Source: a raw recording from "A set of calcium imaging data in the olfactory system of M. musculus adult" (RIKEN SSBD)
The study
In vivo two-photon GCaMP imaging of sensory neuron cell bodies, their axon terminals in glomeruli, and mitral/tufted cells, comparing activity during nasal airflow (natural breathing, artificial sniffing or continuous flow) and during odors at several dilutions.

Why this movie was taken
It is one trial of an odor series, not chosen for what it shows. A living, tracheotomized adult mouse expresses GCaMP3 (brighter when calcium rises) in mitral/tufted cells, probably dendrites in glomeruli (inferred). Odor: octylamine 1:100 (inferred from the label) for 12 s; onset at about 55 s is inferred, not recorded. Artificial sniffing, one cycle per 0.6 s (inferred). Both panels show the same 509 x 24 µm strip, 0.66 µm per pixel, enlarged 3x. Top: fluorescence, fixed contrast, gamma 0.8, lightly smoothed. Bottom: dF/F against the 48-53 s mean, 4 µm blur, detector offset not subtracted: black no change, red +30%, yellow +80%, white +150% or more, blue -25%, cyan -50%. 264 frames, 0.106 s apart, each the mean of 3 scans, cover 48.0 to 75.9 s of 81 s. No motion or bleaching correction; no breathing trace.

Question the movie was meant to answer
Does mitral/tufted calcium in this strip change around the odor period and, if so, where, when and in which direction?

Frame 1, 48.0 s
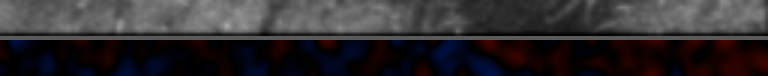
Mitral and tufted cells, the output neurons of the olfactory bulb, appear here probably as apical dendrites packed into glomeruli. Each glomerulus normally gathers axons from sensory neurons sharing one odorant receptor; their glutamate excites the tufts, while periglomerular and other interneurons inhibit both the axon terminals and the output cells. Calcium entering the dendrites through voltage-gated channels and NMDA receptors brightens GCaMP3, so the signal follows spiking and synaptic drive with a lag of tenths of a second. Silencing shows as dimming only if the cells were already active. Airflow alone can drive sensory neurons, which are mechanosensitive (in other work about half of glomeruli respond to it [PMC13116878]), so artificial sniffing may keep this network tonically engaged. The trial asks whether octylamine, an amine, adds to that activity or suppresses it.

At present the strip is in its pre-odor state. Dense, finely textured neuropil, probably several glomeruli, is split by a narrow dark cleft and, farther along, by a wide dim gap with thin processes at its edges. The gap is about 90 µm across, as wide as a typical mouse glomerulus (median diameter about 78 µm [PMC12686850]), so it may be weakly labelled glomerular tissue rather than a juxtaglomerular space or a vessel. Calcium lies close to its baseline mean: small patches sit slightly below it, and the neuropil beyond the wide gap slightly above. This could be sniff-driven or spontaneous activity, or just noise; one frame cannot tell.

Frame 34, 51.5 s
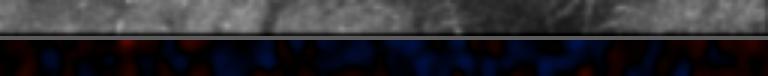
Output-cell dendrites beyond the wide gap are already engaged by airflow: their calcium rises and falls once per 0.6 s artificial sniff, by about 6% from trough to crest, with no odor expected yet. The swing is in step across that whole block, as expected if its tufts share one glomerular input, and the slight elevation there at 48.0 s fits a crest of this rhythm. Sensory neurons responding to airflow itself are the likeliest drive, although traces of odor in the air would also arrive with each sniff. The neuropil past the cleft, between cleft and gap, and in the gap shows no such rhythm above noise, and the tissue hardly moves, so motion is an unlikely cause.

Elsewhere the dendrites stay at baseline, with no sustained rise or fall in any glomerulus. Small patches of dF/F change sign from one frame to the next and do not stay with particular dendrites, which marks them as noise. A faint, strip-wide brightening near 48.6 s lasts about one frame and also covers the dim gap, so it is more likely a shared fluctuation in detected light.

Zero on the dF/F scale therefore already contains sniff-driven activity beyond the gap, and a later suppression there could show as dimming.

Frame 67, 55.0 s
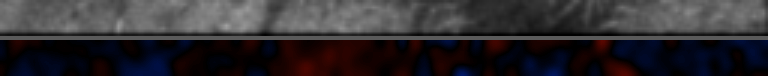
The output-cell dendrites stay near baseline until about 55 s, when the neuropil between the narrow cleft and the wide gap becomes faintly but coherently brighter in dF/F, by about 4-5%. The elevation fills much of that block and begins close to the cleft. A regional pattern like this is what one glomerulus would give if its tufts began receiving shared glutamate input, and it falls near the inferred odor onset. The neuropil beyond the wide gap sits slightly below baseline, but it is in the trough of its sniff rhythm, which continues through this interval at about 4% from trough to crest; this is not suppression.

The elevation between cleft and gap is not yet a response. It is only slightly larger than the biggest pre-odor fluctuations of that block, and at 54.4 s the neuropil on the other side of the cleft showed a similar, weaker elevation that was gone by 55.0 s. This block has shown no sniff rhythm so far, so a spontaneous fluctuation or noise is likelier than a sniff-driven pulse. Octylamine also needs time to reach the epithelium and excite sensory neurons. Persistence within this block over the next several sniffs would favor odor drive.

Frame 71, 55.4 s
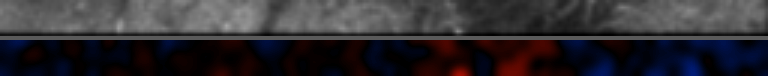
The output-cell dendrites between the cleft and the wide gap do not hold their calcium elevation. It shrinks to a central patch at 55.1 s and is mostly gone by 55.3 s, within about one artificial sniff. That weakens the odor reading raised at 55.0 s and fits a brief sniff-linked or spontaneous fluctuation, or noise.

What does last is tiny: a spot a few micrometres across at the neuropil's border with the wide gap emerges by 55.2 s and stays bright through 55.4 s. It may be a calcium rise in one fine dendritic process, but it lies at the strip's edge, so a small shift bringing a bright structure into view could do the same.

The gap itself swings from below baseline at 55.3 s to patchily above it at 55.4 s. Its low resting fluorescence inflates small changes in light, so this single-frame swing is not yet evidence of dendritic activation. The neuropil beyond the gap stays near or slightly below baseline, with no sign of recruitment.

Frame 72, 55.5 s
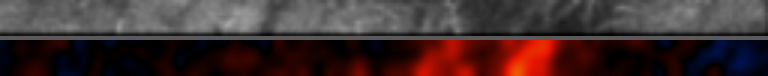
Calcium is probably starting to rise in output-cell processes in and beside the wide gap. Two patches that were weakly positive at 55.4 s strengthen together: one in the neuropil at the gap's near border, which reaches roughly +30%, and one inside the gap, which goes somewhat higher. Because both grow where they already were, the gap's change now looks less like the single-frame swing described earlier. The speed, about a tenth of a second, suits the onset of synaptically driven calcium entry, and the timing suits octylamine-evoked glutamate release soon after the inferred odor onset.

The size is less certain: the gap's dim baseline magnifies a small gain in light, and out-of-focus fluorescence from active dendrites above or below could contribute. A slight tissue shift is also possible, although the neighbouring processes keep their arrangement. The neuropil nearer the cleft shows only weak patches, and that far beyond the gap stays partly below baseline, so this is not strip-wide recruitment. Persistence through the next sniffs would strengthen the odor reading.

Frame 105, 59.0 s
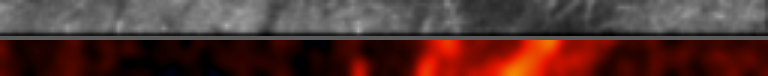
Output-cell processes in and beside the wide gap now hold a calcium rise through about six artificial sniffs, making octylamine-evoked excitation the likeliest reading. Calcium jumps most of the way within about 0.2 s, reaches roughly +80% in the hottest processes by about 56.3 s, then sags to about +55-60% by 59.0 s. On top of this it pulses with each 0.6 s sniff, by about 13% from trough to crest along the band and 8% at the near border, a rhythm this tissue did not show before: the odor is arriving breath by breath. The strongest signal forms an oblique band along a faint process crossing the gap, with separate peaks on bright processes at the near border. Border and band rise, pulse and sag together over about 95 µm, so they probably belong to one weakly labelled glomerulus, whose dim baseline exaggerates its dF/F.

A small bright spot in the neuropil toward the cleft rises at the same moment and stays elevated, while its surroundings remain near baseline; the broad elevation at 55.0 s was not this response starting. The sag could reflect receptor adaptation or inhibition of terminals and output cells. Beyond the gap, calcium creeps from about 4% below baseline to 8-9% above it, a small but steady climb beneath its continuing sniff rhythm, so recruitment there may be beginning.

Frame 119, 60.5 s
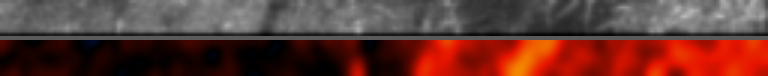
Output-cell dendrites beyond the wide gap are now recruited. The slow climb there reaches about +10% near 59.3 s, then steepens over roughly two artificial sniffs to about +30% across much of the block by 60.5 s. The response thus becomes strong more than four seconds after the gap's, although its ramp began earlier. Fine processes brighten in place in this well-labelled neuropil, so neither a dim baseline nor a shift explains the rise. The far end strengthens first and the tissue nearest the gap follows by several tenths of a second to a second, which argues against activity simply spreading outward from the gap.

A separate glomerulus with its own timing is likely. Its sensory neurons may need octylamine to build up in the mucus, or local inhibition may have held its output cells back. In other mice, raising odor concentration makes strongly responsive glomeruli adapt while weakly responsive ones receive slowly increasing glutamate [PMC8059884], a pattern resembling the sagging gap and this climbing block.

The oblique band still slips, to around +50% at its core, while pulsing with each sniff. Neuropil toward and past the cleft stays near baseline apart from its persistent spot, keeping the excitation regional.

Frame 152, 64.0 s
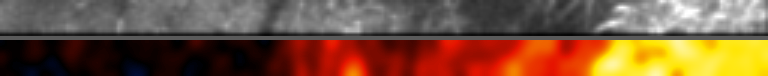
Output-cell dendrites beyond the wide gap are now the most strongly excited in the strip. Their calcium climbs steadily from about +30% to +80-90% by 63.5 s, then nearly levels off. The margin next to the gap, which lagged at 60.5 s, catches up and overtakes the rest, with its fine processes exceeding +100%. A climb over about five sniffs suggests building drive, perhaps from accumulating odor or recurrent excitation among tufts sharing a glomerulus, with slow GCaMP3 decay summing successive pulses. The block keeps pulsing with each sniff, but its crests come about 0.13-0.15 s after those in the gap. Two fixed phases are hard to explain by one shared input or by light spilling over, and fit glomeruli driven by different receptors.

The neuropil between cleft and gap joins in next: a weak rise from about 62 s reaches roughly +20% by 63.3 s and largely holds at 64.0 s, with the persistent spot climbing to about +45%. The tissue keeps its position, so this is unlikely to be movement. Tissue past the cleft stays at baseline, so the cleft probably marks a glomerular border.

The oblique band holds near its 60.5 s level. These staggered time courses favor several inputs with different sensitivities or inhibition over a single common drive, and are compatible with continuing octylamine.

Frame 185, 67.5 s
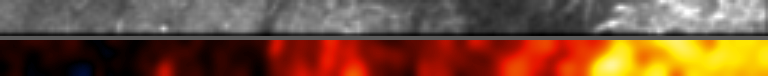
Output-cell dendrites beyond the wide gap hold a plateau near +90% for about five sniffs, with hot processes at the gap margin at +115-135%, then begin to lose calcium: from 67.3 to 67.5 s the block falls from about +90% to +76%, below any sniff trough of the plateau. Until then calcium entry and clearance are probably balanced under continued glutamate drive, though recurrent excitation among tufts could help sustain it; sniff pulses of about 7-9% still ride on it, so breath-by-breath drive continues. The drop comes about 12 s after the gap's response began, matching the odor's duration, and may be the first sign of offset, though two or three frames cannot settle it. The same fine pattern of hotter and cooler processes persists, so individual dendrites keep their relative signals.

The oblique band, still pulsing with each sniff, and the neuropil between cleft and gap hold, with only local flicker. Past the cleft, one small spot brightens in place from about 65 s to roughly +25% while its surroundings stay near baseline, perhaps a single process activated or drifting into focus. The patch at the cleft's edge appears only at 67.5 s, where a slight shift of that steep border could produce it.

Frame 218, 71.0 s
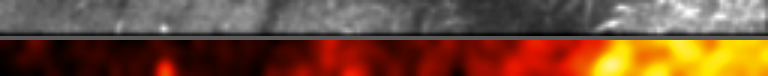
Every responding region loses calcium together, so octylamine's drive is probably being withdrawn. Dendrites beyond the wide gap fall from about +90% on the plateau to +70% by 68.3 s; the gap band drops from +34% to about +23%, the near border from +21% to +15%, and the neuropil between cleft and gap from +19% to +13%. Tissue past the cleft does not change, so bleaching or a loss of light cannot explain it. The fall starts about 12 s after the gap responded, fitting the end of the exposure. The gap also loses most of its sniff pulses, down to about 3%, as expected if breaths no longer deliver odor to that glomerulus.

Yet the fall stops partway. Dendrites beyond the gap then hold near +70%, and near +80% at the gap margin, to 71.0 s. The early drop took well under a second, so slow indicator kinetics alone would not hold this level. Odor lingering in mucus, slow sensory-neuron recovery or recurrent excitation among tufts could. The neuropil between cleft and gap now pulses with each sniff, by about 4%, although its mean is lower.

The oblique band recovers slightly from about 70 s. The cleft-edge patch was gone in the next frame after 67.5 s, favoring a brief shift. Past the cleft, the single spot dips to about +15-17% near 69 s, then strengthens to about +35%: either one process's own activity or focus drift.

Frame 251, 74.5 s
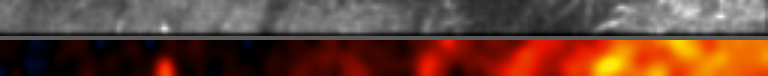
Output-cell dendrites beyond the wide gap are losing calcium again, in a second and slower phase after the quick drop near 67.5 s. After holding near +70% they decline from about 71.5 s to roughly +54% at 74.5 s, while the gap margin falls from about +78% to +61%, its hottest processes staying near +80-85%. This is far slower than the first drop, so residual glutamate drive is probably tapering as octylamine clears, although adaptation or inhibition could contribute. Bleaching cannot explain it, since tissue past the cleft stays a few percent above baseline throughout. The block still pulses with each sniff, by about 7%, so its output cells continue to follow airflow.

The neuropil between cleft and gap fades to about +8%, losing most of its late, weak recruitment but keeping its small sniff rhythm. The oblique band instead holds at about +28% on average, with its core near +35%, and no longer shows sniff pulses above noise. Processes at the gap's near border creep up slightly to about +20%, through renewed local activity or a small focus change. Recovery is therefore regional, without one common time course. The spot past the cleft persists near +35% without recruiting its neighbours.

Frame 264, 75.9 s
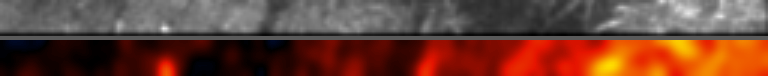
Output-cell dendrites beyond the wide gap remain active as the movie ends, more than eight seconds after calcium first fell near 67.4 s. Their decline has slowed but continues: the block slips to about +50%, and the gap margin averages about +58%, with a small peak near +80%. Some residual drive probably persists, from lingering octylamine or recurrent excitation among tufts; sustained dendritic calcium would look similar.

The oblique band and the gap's near border hold, near +28% and +20% on average with peaks around +30-35%. The neuropil between cleft and gap brightens briefly at 74.7 s and again near 75.4 s, about one sniff apart, so these are crests of its small sniff rhythm rather than renewed recruitment.

Across the trial, calcium rises regionally and in stages, first in the gap, then beyond it, then weakly between cleft and gap. All three fall together near 67.5 s and recover only partly. No sustained suppression is visible, including beyond the gap, where sniff-driven activity before the odor would have allowed it to show. Tissue past the cleft stays within a few percent of baseline apart from its persistent spot. Octylamine-evoked excitation is likeliest: onset and fall are about 12 s apart, like the exposure. Without a recorded onset or a blank trial it is not proved, and full recovery is not seen.

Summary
Mitral and tufted cells receive odor input through apical tufts in glomeruli, where sensory axons release glutamate and interneurons restrain both partners. Calcium entering active dendrites brightens GCaMP3. Before the odor, dendrites beyond the wide gap already pulse with each 0.6 s sniff, by about 4-6%; the rest of the strip shows no clear rhythm. At about 55.4-55.5 s calcium jumps in and beside the gap, probably one weakly labelled glomerulus, peaks near +80% around 56.3-57 s and sags to about +50%, pulsing with each sniff. Beyond the gap a slow ramp passes +10% near 59.3 s, reaches +80-90% by 63.5 s and holds. The neuropil between cleft and gap joins weakly from about 62 s. From about 67.4 s all three fall together, the block beyond the gap from +90% to +70%, and the gap's sniff pulses fade. A plateau and slow decline leave about +50% beyond the gap at 75.9 s. Staggered glomerular excitation by octylamine, partly outlasting the odor, is the likeliest account.

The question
Yes for where, when and direction; the cause is probable. The 48.0 s frame shows baseline; 55.5 s shows the first clear rise in and beside the gap; 60.5 s shows recruitment beyond it; 64.0 s shows that region's plateau and the weaker rise between cleft and gap; 71.0 s shows the reduced level after the common drop; 75.9 s shows incomplete recovery. Sustained change is upward. No region shows sustained suppression; this means most beyond the gap, where sniff-driven activity was present, because inhibition of silent cells would be invisible. Onset and drop are about 12 s apart, like the exposure, and three other octylamine trials of this field repeat the order, the drop and the pre-odor sniff rhythm. The response is therefore locked to the stimulus, but without a blank or another odor it cannot be called specific to octylamine. Response sizes are uncertain because detector offset was not subtracted and the gap is dim. Glomerular borders and dendritic identity are inferred.

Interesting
1. Dendrites beyond the gap become strongly active about four seconds after the gap, end stronger, and crest about 0.13-0.15 s later within each sniff. The delay recurs in the other trials, where it is shorter, about 2.5-3.5 s to reach +20% against 4.5 s here. Slower odor build-up, lower sensitivity or early inhibition could explain it; in other mice the glutamate input itself can adapt in some glomeruli and grow slowly in others [PMC8059884]. I am confident of the delay, unsure of the cause. Dilution series, imaging sensory terminals alongside output cells and locally blocking GABA receptors, would separate these.

2. Near 67.5 s the gap loses most of its sniff pulses while dendrites beyond it keep theirs and stay at +70%, then +50%. The quick initial fall shows that GCaMP3 kinetics alone cannot hold this. Lingering odor, slow receptor recovery or recurrent excitation could. Confidence is good for the persistence, low for its source. A photoionization detector at the nose and simultaneous terminal imaging would show whether input also persists.

3. Past the cleft, one spot rises from about 65 s, dips, then climbs to about +40% by the end while its neighbours stay quiet. It does not appear in the other three trials, so it is not a regular odor response. It could be a single dendrite active by itself, or slow focus drift. Confidence is low. Volumetric imaging with a calcium-insensitive red marker, followed by tracing the process, would decide.

